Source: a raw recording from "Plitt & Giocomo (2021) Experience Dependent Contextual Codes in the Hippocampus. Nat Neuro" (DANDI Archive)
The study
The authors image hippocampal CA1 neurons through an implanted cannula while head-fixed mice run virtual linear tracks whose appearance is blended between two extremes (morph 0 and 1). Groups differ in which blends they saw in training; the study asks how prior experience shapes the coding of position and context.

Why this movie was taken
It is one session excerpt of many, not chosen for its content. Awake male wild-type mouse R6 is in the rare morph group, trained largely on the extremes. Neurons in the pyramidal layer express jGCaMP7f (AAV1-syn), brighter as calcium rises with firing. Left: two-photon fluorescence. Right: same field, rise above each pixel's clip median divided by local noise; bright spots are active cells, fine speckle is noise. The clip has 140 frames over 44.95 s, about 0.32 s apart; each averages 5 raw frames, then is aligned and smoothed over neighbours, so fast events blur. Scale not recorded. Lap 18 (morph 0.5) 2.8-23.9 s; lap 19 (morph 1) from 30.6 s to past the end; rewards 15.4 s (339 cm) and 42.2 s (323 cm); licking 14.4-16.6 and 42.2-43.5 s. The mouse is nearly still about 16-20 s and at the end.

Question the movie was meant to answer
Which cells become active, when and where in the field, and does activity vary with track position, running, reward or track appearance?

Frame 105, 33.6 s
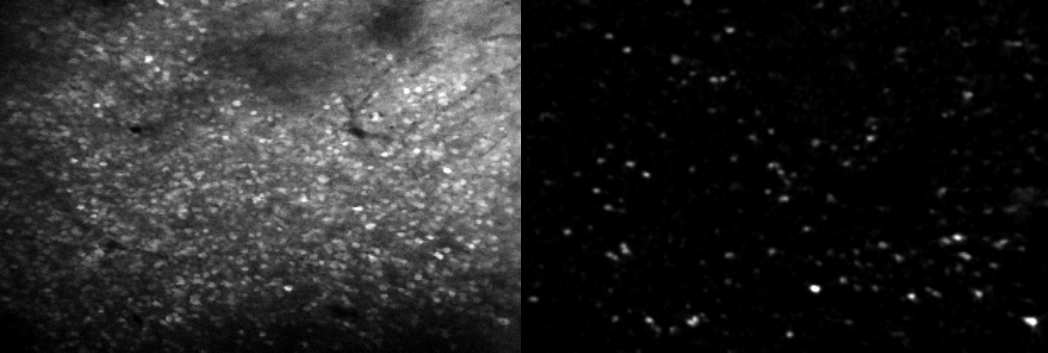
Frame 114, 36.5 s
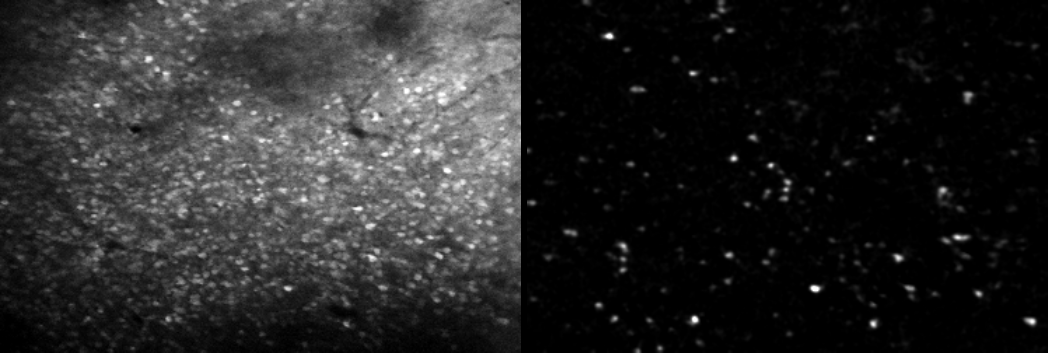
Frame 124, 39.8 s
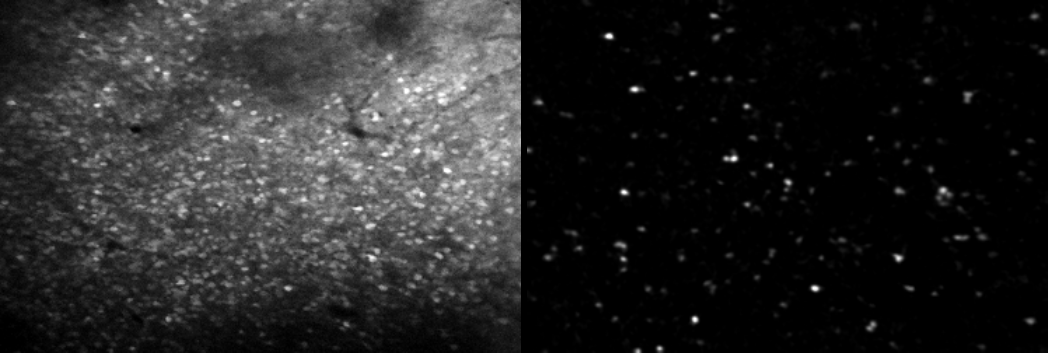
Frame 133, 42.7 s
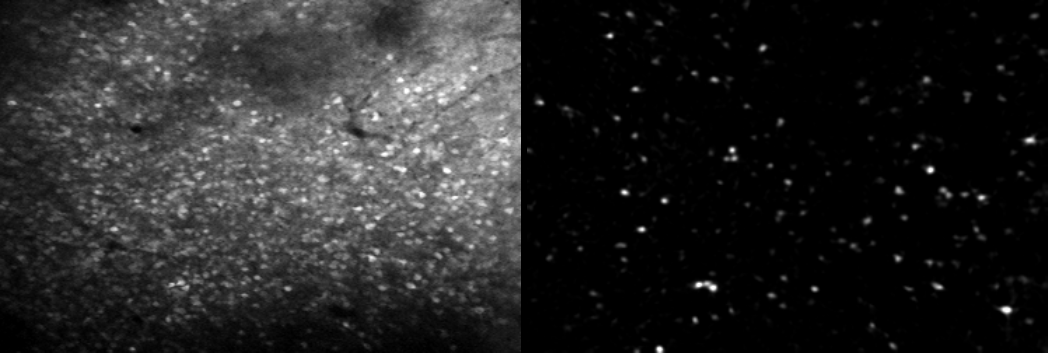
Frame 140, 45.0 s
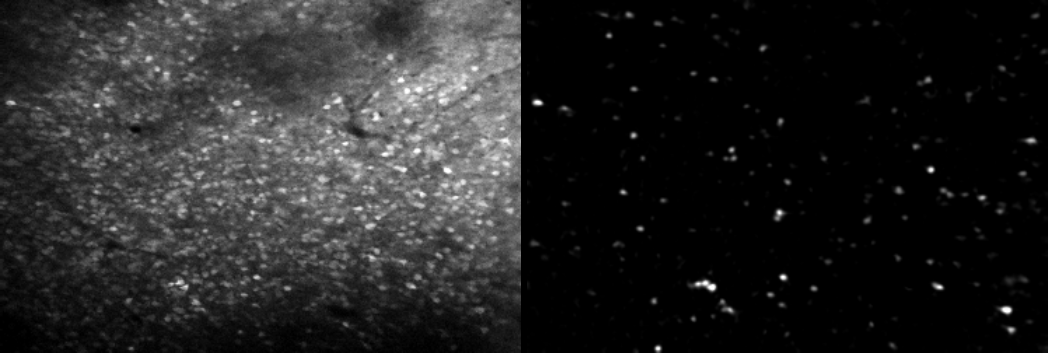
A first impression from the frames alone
A small group of cells rises after both rewards and stops, on different morphs. Shown: 5 of 11 clear risers after the lap 19 reward had also risen after the lap 18 reward (1.5 expected), while overlap over the rest of the track was near chance. Their onsets come around or after the stop rather than on approach. Inference: these may be rest-active, reward-site or consumption-related cells that keep their role across contexts. Established elsewhere: CA1 place cells can keep coding location during stillness, and ripples occur at rest. The sample is five cells and two stops.

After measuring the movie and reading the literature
Few hippocampal cells shared by two reward stops
In one mouse, about five brain cells that lit up around one reward stop lit up again around the next reward stop on a different-looking virtual track; of the four that could be found in another recording, two again fired near the reward and two fired well before it while the mouse ran, so a fixed reward or rest role is not shown.

The test that would settle what these cells signal, many rewarded and unrewarded stops with speed and licking separated, cannot be run on two stops. What can be said is narrower.

A mouse runs two laps on differently blended tracks and stops for reward at 339 cm, then 323 cm. Cells lighting up at both stops are more common than chance: 6 of the 23 cells rising above 5 SD after the second reward had risen after the first (1.8 expected), 7 of 31 at 4 SD, but only 9 of 44 at 3 SD, not significant. The excess held in 138 of 144 choices of window and threshold, and was absent against earlier parts of the second lap. Five cells are clear, brightening 18-82% at the second stop and near-silent in the rest of both laps. The tissue warps by up to 0.9 pixel at both stops; the rises are compact and mostly outlast it, though a focus shift could not be measured. Two corrections: 1 of 5 rises before reward at both stops, and the laps also resemble each other at the start.

The cause is untested, but a sister recording of the same field, aligned to half a pixel, constrains it. Four of the five clear cells are in view. Two again rise near reward, 1.3 s before it. Two, with the weak sixth cell, rise at 255-301 cm, 7-11 s before reward, while the mouse runs. So stillness or consumption is not required for those two. More broadly, of 19 late-starting lap 19 cells active in both recordings, 14 began at 250-316 cm while running, and 4 around reward, no more than chance. That population, mostly approach cells, is place-ordered; the few cells starting after reward are mixed (2 of 5 in that zone, 2 near reward, 1 at an unrewarded stop).

Several results go against a pure place reading. Four of the five clear cells had not half-risen when the first lap passed the second stop's position, and first-stop risers as a whole exceed chance at both the reward and the unrewarded stop of the sister recording. Session order is unknown, so cells may have changed role. I therefore favour a mixed group of late-track or reward-zone cells at about 50%, with reward-relative cells at 33%.

Three other mice show no significant overlap, from low counts. CA1 cells that follow reward across environments, in sequences and with daily turnover, are already reported by the same laboratory (PMC12229899). The source paper could not be opened. The overlap is real but small, and most likely an instance of known coding.

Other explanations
1. Reward-relative cells or a short sequence around reward, kept across contexts (about 33%). For: different morphs and stop positions; partly similar order; 2 of 4 clear cells keep near-reward timing in 567. Against: 2 of 4 do not; no significant repeat in 3 other mice; daily turnover could rescue it.
2. Rest-active or ripple-related cells (about 8%). For: several rise in stillness; lap 18 risers as a whole exceed chance at the unrewarded stop in 567 (13 vs 6.5, p=0.006); a few other cells link it to the 17-19 s stop (correlation 0.39, 0.20 without the top three). Against: the shared group does not (1 vs 0.9), apart from a small bump in (153,183); 2 of 4 clear cells fire while running.
3. Warp or focus shift (about 6%). For: similar warp at both stops; correcting it cut shared risers above 3 SD from 14 to 9; warp regression on all frames removed all overlap, though warp and stop coincide; true focus change was not measurable. Against: compact rises of 18-152%, outlasting the warp; matched cells active in 567 while running.
4. Chance (about 3%).

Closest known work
PMC12229899 (Sosa, Plitt & Giocomo 2025; opened) is nearest: the same laboratory finds CA1 subpopulations keeping their firing position relative to reward when reward moves, within and across virtual environments, in ordered sequences densest after the reward-zone start, with day-to-day turnover; it separates speed and licking by GLM and uses omission trials. Same: CA1 imaging, reward moved, environment changed, ordered firing around reward. Differs: hidden reward zones, many laps. Left as new: only that it is on morphed tracks, in two stops and five cells.
PMC13400744 (Sartorato et al. 2026; opened): CA1 place cells keep coding location in brake-imposed immobility. Differs: electrophysiology, no change of context.
PMC7023678 (Gauthier & Tank 2018): not available; known here only as cited in Sosa, a small population active at reward sites even when moved.
PMC12229891 (2025; abstract only): CA1 cells referenced to space or goal.

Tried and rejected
Warp as cause: measured in 12 blocks and corrected; overlap above 4 and 5 SD survives, above 3 SD it loses significance in the main windows. Warp regression: all-frames fit left 0 shared cells, a fit outside the stops gave a different, extrapolated set of 17; neither interpretable, since warp and stop coincide. Fixed field at 320-325 cm: rejected for four of the five clear cells, not half-risen when lap 18 passed there. Raw trace correlation was dominated by slow calcium decay and replaced by rise-only vectors. Not runnable here: regression over many laps, reward omissions, ripple recording.
Processing: 5-frame averaging and 1-2-1 smoothing blur onsets by roughly half a second and could reorder near-simultaneous cells, but cannot create matching responses at stops 27 s apart. The clip-median baseline does not affect raw brightness at cell level. The excerpt limits the sample to two stops and ends 2.8 s after the second reward.

